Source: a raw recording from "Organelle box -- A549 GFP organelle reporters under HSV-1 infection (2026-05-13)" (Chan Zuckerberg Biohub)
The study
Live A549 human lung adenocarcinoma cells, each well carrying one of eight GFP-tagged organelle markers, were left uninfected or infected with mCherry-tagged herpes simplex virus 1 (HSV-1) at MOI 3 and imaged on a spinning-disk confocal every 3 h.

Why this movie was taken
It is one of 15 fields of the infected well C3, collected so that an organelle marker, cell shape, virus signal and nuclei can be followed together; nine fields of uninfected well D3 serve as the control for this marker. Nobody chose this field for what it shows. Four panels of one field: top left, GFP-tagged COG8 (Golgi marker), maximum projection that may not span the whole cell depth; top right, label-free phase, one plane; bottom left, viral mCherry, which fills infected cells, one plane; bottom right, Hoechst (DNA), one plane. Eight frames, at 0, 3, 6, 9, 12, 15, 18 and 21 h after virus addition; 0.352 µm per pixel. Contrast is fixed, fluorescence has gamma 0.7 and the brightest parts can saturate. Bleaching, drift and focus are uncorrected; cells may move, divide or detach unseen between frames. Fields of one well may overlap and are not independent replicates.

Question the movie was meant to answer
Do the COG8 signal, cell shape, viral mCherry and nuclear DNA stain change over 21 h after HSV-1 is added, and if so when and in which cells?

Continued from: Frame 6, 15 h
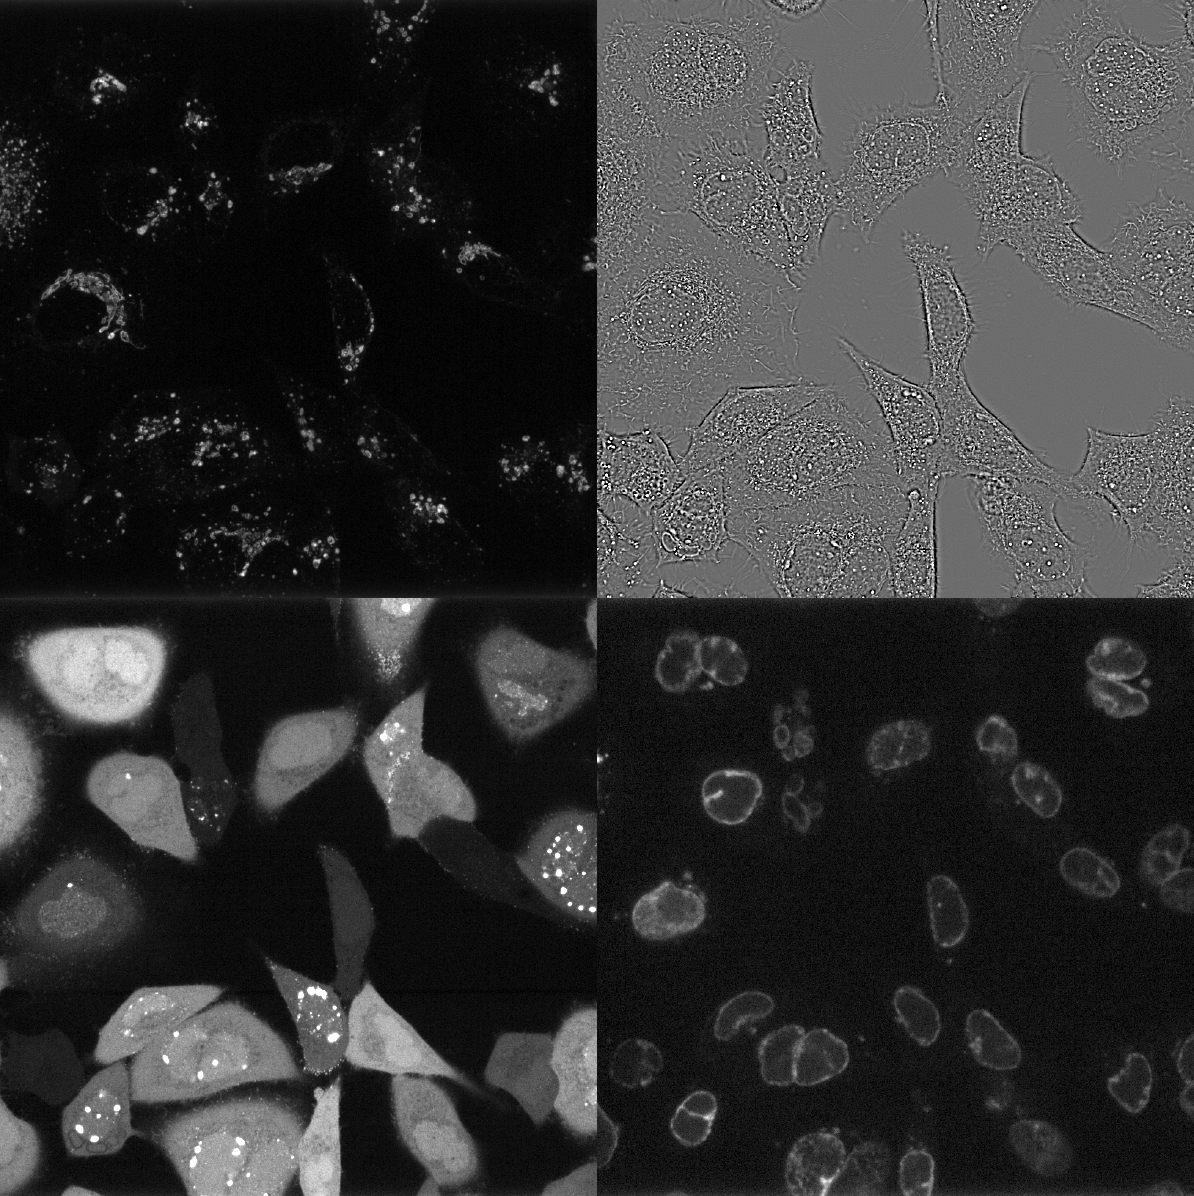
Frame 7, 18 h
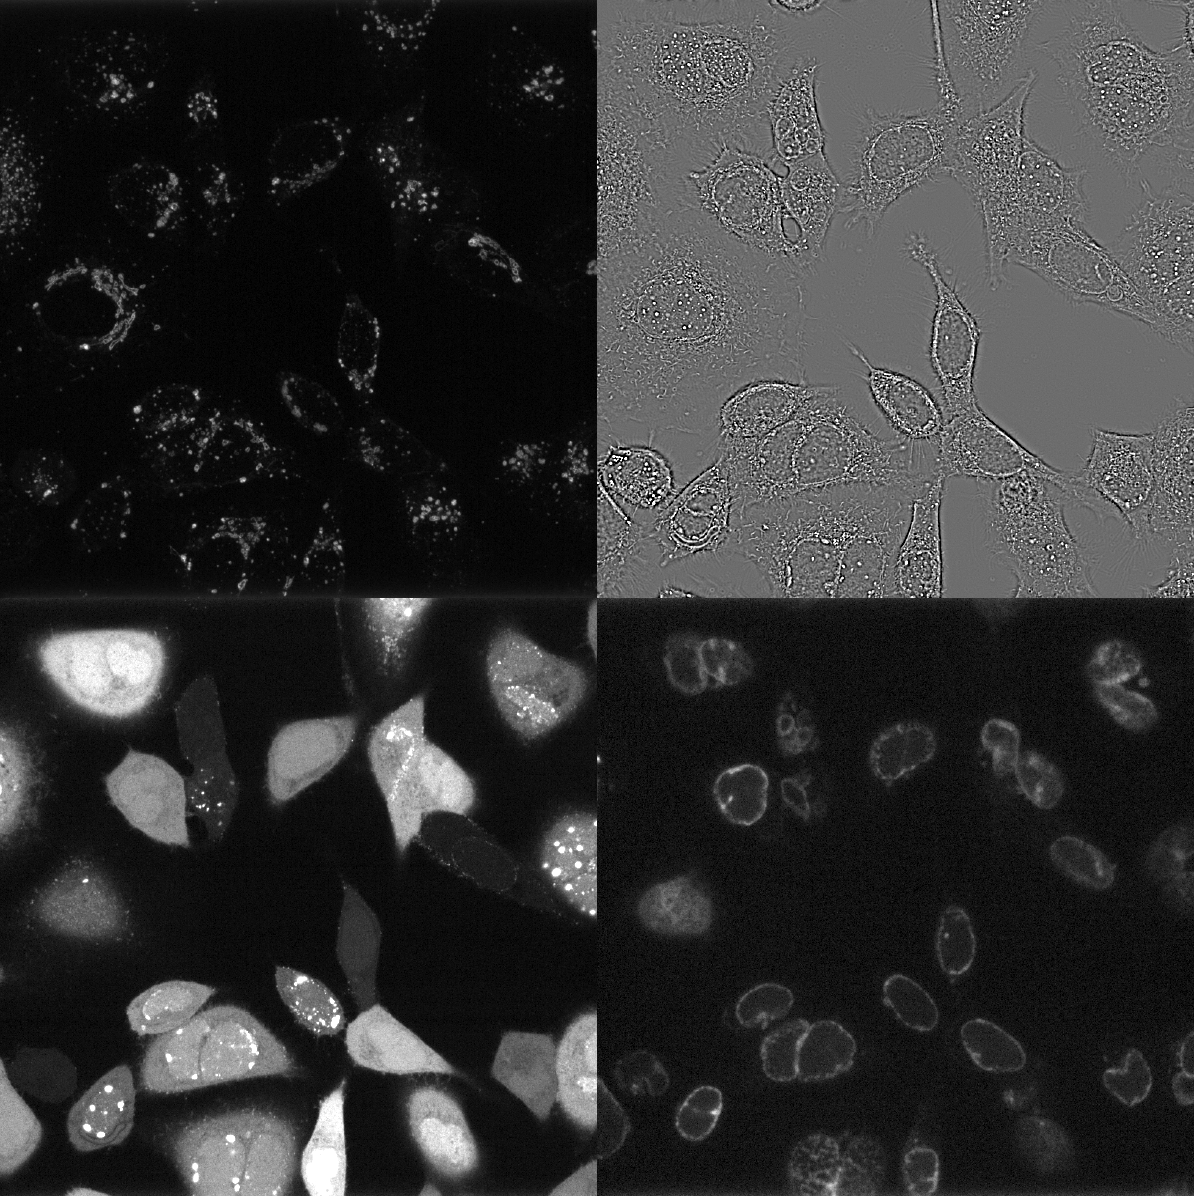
Infected cells are now in a late, cytopathic phase, with several rounding up as their adhesion probably weakens. The tapered cell has lost most of its long process and drawn its cytoplasm close around the nucleus. The small cell above the large binucleate one and a faintly positive cell at the lower left have also contracted.

Viral protein is being redistributed. In the large binucleate cell, separate foci have become a bright arc and strands along one nuclear rim, perhaps at marginalised chromatin or the nuclear envelope, where capsids exit. The late right-hand cell now has a faint mCherry nuclear outline and edge puncta, possibly particles, despite little diffuse fill.

COG8 dispersal has reached cells that resisted it: the upper-left binucleate cell's cluster has shed scattered puncta, and the upper middle cell's crescent now surrounds its nucleus. In the late cell it remains an elongated ribbon.

The two adjoining upper cells keep different mCherry levels: the right-hand one is now well over half as bright again as its neighbour, and puncta line the junction. Freely mixed cytoplasm should not hold such a step, so they are probably still separate cells.

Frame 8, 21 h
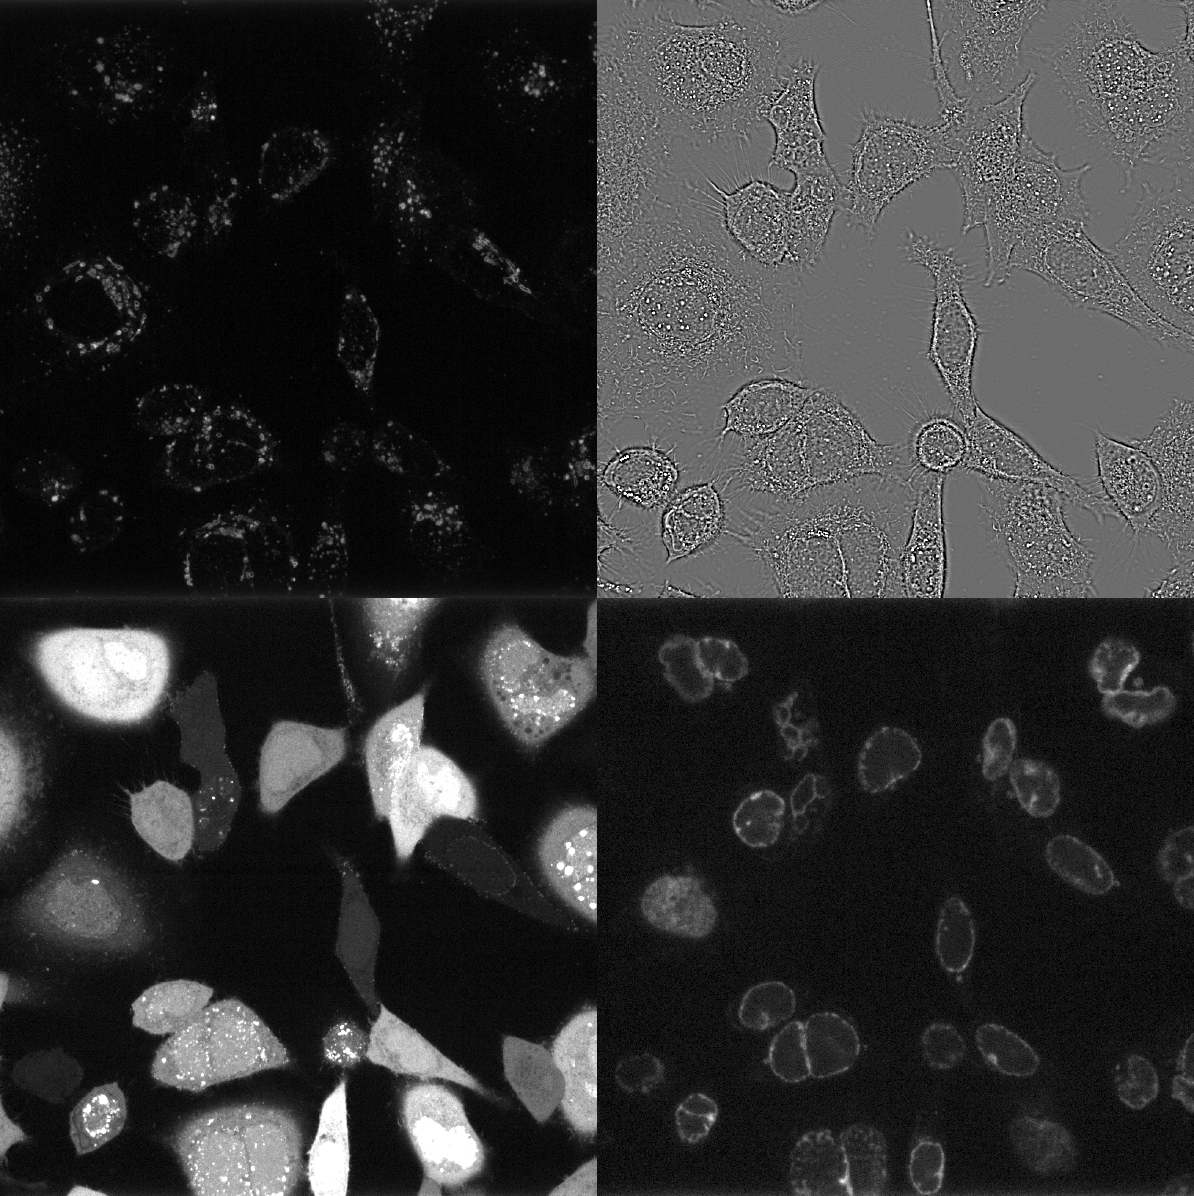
Late infection appears to be spreading viral protein beyond the nuclei while more host cells lose their grip. In the large binucleate cell, the bright arc and strands have broken into many small puncta over both nuclei and the surrounding cytoplasm; its small neighbour and the binucleate cell below show a similar shift, and the upper-right binucleate cell also has cytoplasmic puncta. Capsid egress and cytoplasmic assembly would fit, but focal breakup or a change of plane could contribute, and single particles cannot be identified here.

The tapered cell has rounded into a small ball, and the upper-left hollow-nucleus cell has contracted, leaving retraction fibres. At the lower left, a focus-bearing cell has also shrunk and pulled in beside its rounded neighbour. All keep mCherry, so none has visibly lysed.

COG8 is now scattered in the upper-left binucleate cell. Around the huge cell's nucleus it has broken into about twice as many separate pieces, whereas the late right-hand cell retains an elongated cluster.

The fragmented daughter nuclei persist as Hoechst-rimmed chambers without collapsing as apoptotic chromatin did. The mCherry step between the two adjoining upper cells persists, so their cytoplasms have not visibly mixed.

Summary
HSV-1 replicates its DNA in the nucleus and uses Golgi-derived membranes to process its glycoproteins and envelope its capsids, so productive infection strains both. At 0 h, cells had textured chromatin and mostly compact, juxtanuclear COG8 without detectable mCherry. One cell had died by 3 h, before any reporter signal, so its death cannot be assigned to virus.

By 6 h, mCherry appeared in a subset, Hoechst-poor voids opened in many nuclei, probably as replication compartments displaced chromatin, and the sheet retracted. Between 3 and 9 h, four pairs of neighbouring cells probably fused into binucleate cells. Some retracted cells later respread. From 9 to 15 h, mCherry strengthened and reached later cells, and viral protein gathered into nuclear foci in some. Golgi ribbons broke into fragments or stretched around nuclei, as in infected fibroblasts (PMC7948757), occasionally regathering, as in the huge left-hand cell between 12 and 15 h. By 18–21 h, several cells had rounded or contracted, and in the large lower binucleate cell foci gave way to many small puncta reaching the cytoplasm, compatible with egress but not proof of it.

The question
Yes, all four readouts change, unlike in two uninfected control fields. mCherry is absent at 0–3 h, above control levels in about a third of cells at 6 h, in most by 9 h and in every measured nucleus by 15 h, at very different levels. Hoechst-poor interiors appear from 6 h, reaching the late right-hand cell by 15 h; control nuclei stay textured. Cell shape changes most at 6 h, including in mCherry-poor cells, then again at 18–21 h; control sheets instead close their gaps and keep dividing. COG8 is altered in some cells at 6 h and dispersed in most by 12–21 h, while control Golgi stay compact or ribbon-like. Its brightest signal falls about 70% here against under 30% in controls, so bleaching alone cannot explain the dimming. Overall Hoechst dimming occurs in controls too. Infection is therefore the likeliest cause, but the control is one other well, and 3 h sampling leaves event order uncertain.

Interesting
1. Early fusion probably made the binucleate cells. The upper-left, upper-right and large lower pairs joined by 6 h and another lower pair by 9 h, each ending with one mCherry-filled outline, touching nuclei and merged COG8. Another field of this well gained a rosette of several nuclei in one cell by 9 h. Confidence is moderate to high; overlap could mimic single cases. Two adjoining upper cells kept an mCherry step at 18–21 h, so contact alone was not enough. Fusion this early could come from new viral glycoproteins or, in some strains, from incoming virions (PMC1779275). Test with mixed cytoplasmic labels, a membrane dye and blocked viral protein synthesis.

2. Chromatin displacement is uncoupled from reporter brightness. The late right-hand cell is hollow at 15 h yet dim at 21 h, with mCherry outlining its nucleus. Infection may stall after DNA replication, or the reporter may lag. Confidence is high in the mismatch, low in its cause. Test by staining ICP8 and a late protein in the same cells.

3. The probable daughters keep chambered nuclei from 9 to 21 h with weak mCherry. Faulty mitosis may limit viral expression; confidence is low. A multilobed nucleus also persists in an uninfected field, so virus need not be the cause. Test with faster imaging of H2B and lamin, with and without virus.

